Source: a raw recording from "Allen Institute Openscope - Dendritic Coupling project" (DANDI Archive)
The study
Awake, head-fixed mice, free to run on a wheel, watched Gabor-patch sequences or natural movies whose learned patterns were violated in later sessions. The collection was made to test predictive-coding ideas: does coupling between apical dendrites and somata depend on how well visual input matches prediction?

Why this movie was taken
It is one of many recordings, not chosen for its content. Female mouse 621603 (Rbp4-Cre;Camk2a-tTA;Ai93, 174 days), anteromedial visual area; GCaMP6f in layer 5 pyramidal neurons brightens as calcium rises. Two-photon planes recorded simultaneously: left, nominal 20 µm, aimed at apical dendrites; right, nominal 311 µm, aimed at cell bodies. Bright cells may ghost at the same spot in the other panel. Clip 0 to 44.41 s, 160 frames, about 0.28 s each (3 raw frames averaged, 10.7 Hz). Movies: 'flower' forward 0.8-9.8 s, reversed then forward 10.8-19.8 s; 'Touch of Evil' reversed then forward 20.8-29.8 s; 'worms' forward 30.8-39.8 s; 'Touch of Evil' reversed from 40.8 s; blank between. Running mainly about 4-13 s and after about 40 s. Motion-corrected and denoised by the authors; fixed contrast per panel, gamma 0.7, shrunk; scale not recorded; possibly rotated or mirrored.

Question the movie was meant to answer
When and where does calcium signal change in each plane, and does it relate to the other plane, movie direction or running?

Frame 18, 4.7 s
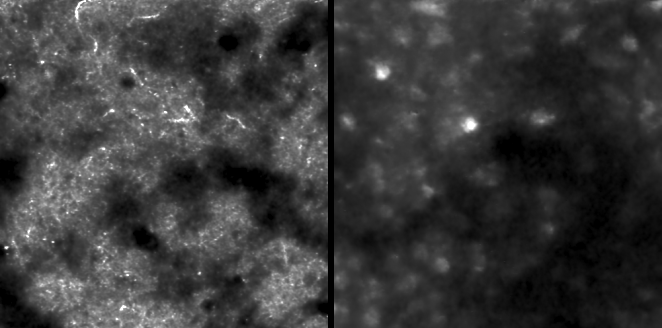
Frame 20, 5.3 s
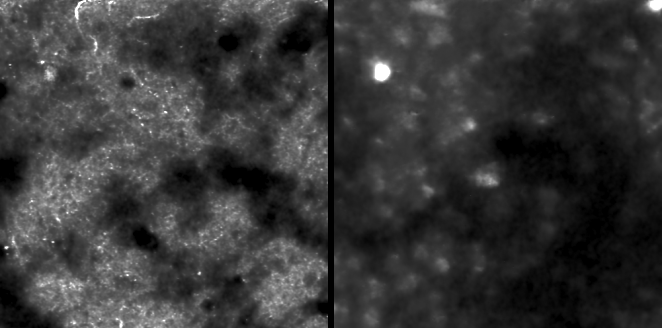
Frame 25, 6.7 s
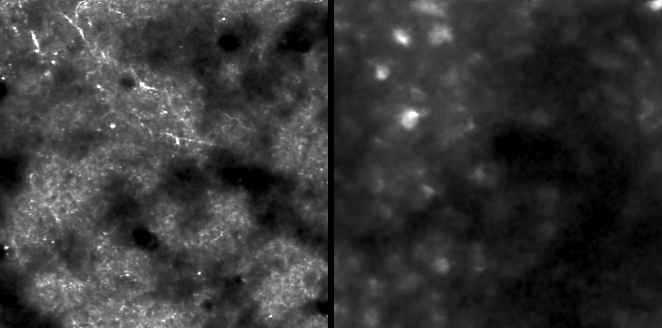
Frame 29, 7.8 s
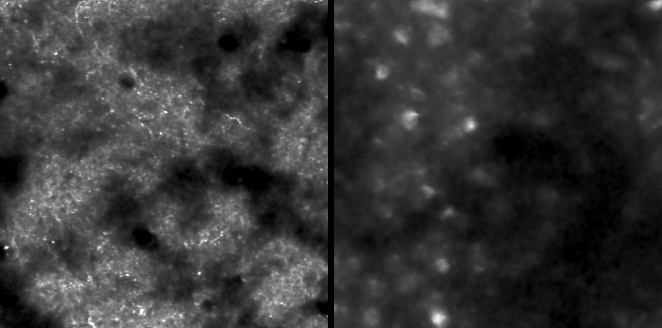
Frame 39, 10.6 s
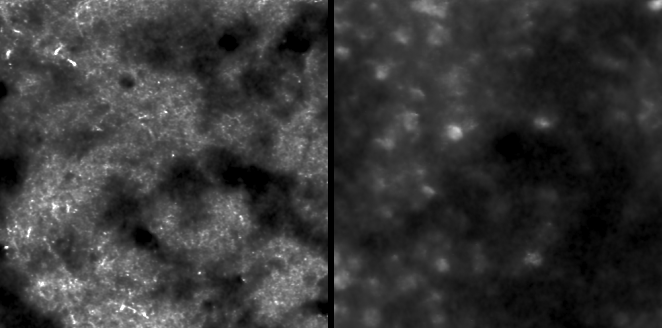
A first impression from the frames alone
One soma's strong bouts come with tuft branches, its weak bouts mostly do not. Seen: bouts at 4.5 and 8.1 s, which are bright or saturating, light the mid-right segment and its neighbours. Weaker bouts at 18.2, 24.9 and 27.7 s bring one faint branch or none. The upper-left soma shows a similar contrast: its 5.0 s burst comes with a curved branch, its weaker 19.6 and 34.9 s bouts do not. Established: many layer 5 somatic transients are attenuated before the tuft, and bursts invade better than single spikes. Inference: a graded or threshold-like invasion, measurable cell by cell. Alternatives are that small tuft signals fall below detection, or that arousal changes dendritic excitability, because both strong left-flank bouts fell around the first run and all its weak ones at rest.

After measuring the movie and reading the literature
Weak cell bursts fade before outer dendrite tips
In one deep-layer cell of a mouse's visual cortex, two strong bursts each lit the same separate pieces of surface dendrite, a middling burst lit only the two pieces nearest the cell, and two weak bursts lit none, much as earlier work in primary visual cortex found that small signals often fail to reach the dendrite tips.

Not testable here: whether soma and branches are one traced cell, and whether burst size or running decides, since both strong bouts came with the first run and the others at rest. What follows concerns one cell and five bouts.

The soma's unsaturated halo rose 0.195 and 0.205 in two early bouts, then 0.067, 0.044 and 0.047; other rings agree. Segments picked from the second bout alone lit again in the first, which supports common ownership without proving it. Their pooled signal was 0.207 and 0.199, then 0.029, 0.000 and -0.002, against proportional predictions of 0.068, 0.045 and 0.048: 7-9 null SDs short. Picking segments from the other strong bout gives the same pattern. So the reader's contrast is real, and the pooled failure lies above the noise floor.

In the single middling bout, S1 kept its proportional share, S2 fell to about half, and S3 and S4 stayed dark. This looks graded by branch. It is not simply distance: S2 is laterally nearer than S1 but weaker. S1 by itself would not reject linearity. The upper-left soma agrees but has one strong bout, so its branches are unassigned.

Could processing have made it? No projection was used. Averaging three frames dilutes brief events in both planes. White clipping understates strong branch peaks, making the result conservative; black clipping is absent. Shrinking is common to all bouts. The excerpt gives only five bouts and the running confound. The authors' denoising could suppress brief weak branch signals and cannot be tested. Local focus and registration look stable, but S4 was brighter during soma-silent running frames.

Elsewhere, 5 of 75 eligible somata, this one included, had an arbor above chance. Of 16 weak bouts in the other four, 15 fell short of linear and one did not. Two of these cells share segments; the others exceed chance modestly (84 against 63 px) or have one segment. A mispaired soma would look the same, so these are suggestive. One comes from a mouse that never ran, arguing against running as a requirement.

No paper describes this recording. Francioni et al. (PMC6974354) already showed that small layer 5 events are lost towards the tuft, that branch-specific events are the smallest, and that locomotion does not change coupling. What remains is an example in AM with one partially invaded bout. Attenuation of weak activity is the likely explanation; its mechanism, and linear, threshold or indicator origin, are inferred and unresolved.

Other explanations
1. Running or arousal (about 20% as main cause). For: both strong bouts lie at the first run, all three others at rest; fully confounded in this cell. Against: one candidate in a never-running mouse shows the contrast, and Francioni et al. found no locomotion effect.
2. Indicator nonlinearity (about 35% as contributor). For: the pooled exponent about 1.8 is one an indicator could give (established knowledge). Against as sole cause: branches span exponents 0.8-3.4 in one bout, though they may differ in calcium load.
3. Detection floor: rejected for the pooled arbor and S4 (7-10 SD); not for S1 or S3 in D and E (2.5-3.4 SD).
4. Another co-active cell's branches (about 20% for S3-S5, less for S1 and S2, which light at C too). Two coincidences only; the 244 px arbor exceeds chance from A (50) clearly but from B's partner frame only modestly (208).
5. Axial shift with running (about 5-10%): see S4 baseline; texture unchanged, S1 visible at rest.
6. Authors' denoising removing brief weak branch events (about 10%): untestable.

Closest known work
Nearest: PMC6974354, Francioni et al. 2019 (opened at passages and one long section). Same: in V1 layer 5, smaller events are likelier to be lost towards the tuft (about 40% of somatic events), branch-specific events are rare and of smallest amplitude, and ex vivo work points to low-frequency back-propagating spikes; captions indicate Figs 3C, 5B and 5C plot this. Differs: V1, sparse labelled and traced cells, no locomotion effect. Left as new: an example in AM, and one partial bout. PMC13050696 (passages): review of frequency-dependent and branch-specific back-propagation failure; I read mainly cellular recordings. PMC13537764 (passages): frontal tuft and soma encoding. PMC10860604 (passages): same stimulus family, different cells. PMC10192216 (abstract only): related dataset. Beaulieu-Laroche et al. 2019: only as cited in PMC6974354; not found.

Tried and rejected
Soma core amplitude (clips). Black clipping hiding weak branch signal: no zero pixel in any segment. Crosstalk as source of the branches. In-plane drift. Counting all replicated pairs as repeats: 70 of 75 eligible somata had no arbor above chance, including (209,122), 42 px against up to 244. A strict tuft-wide threshold is not favoured, as C is partial.

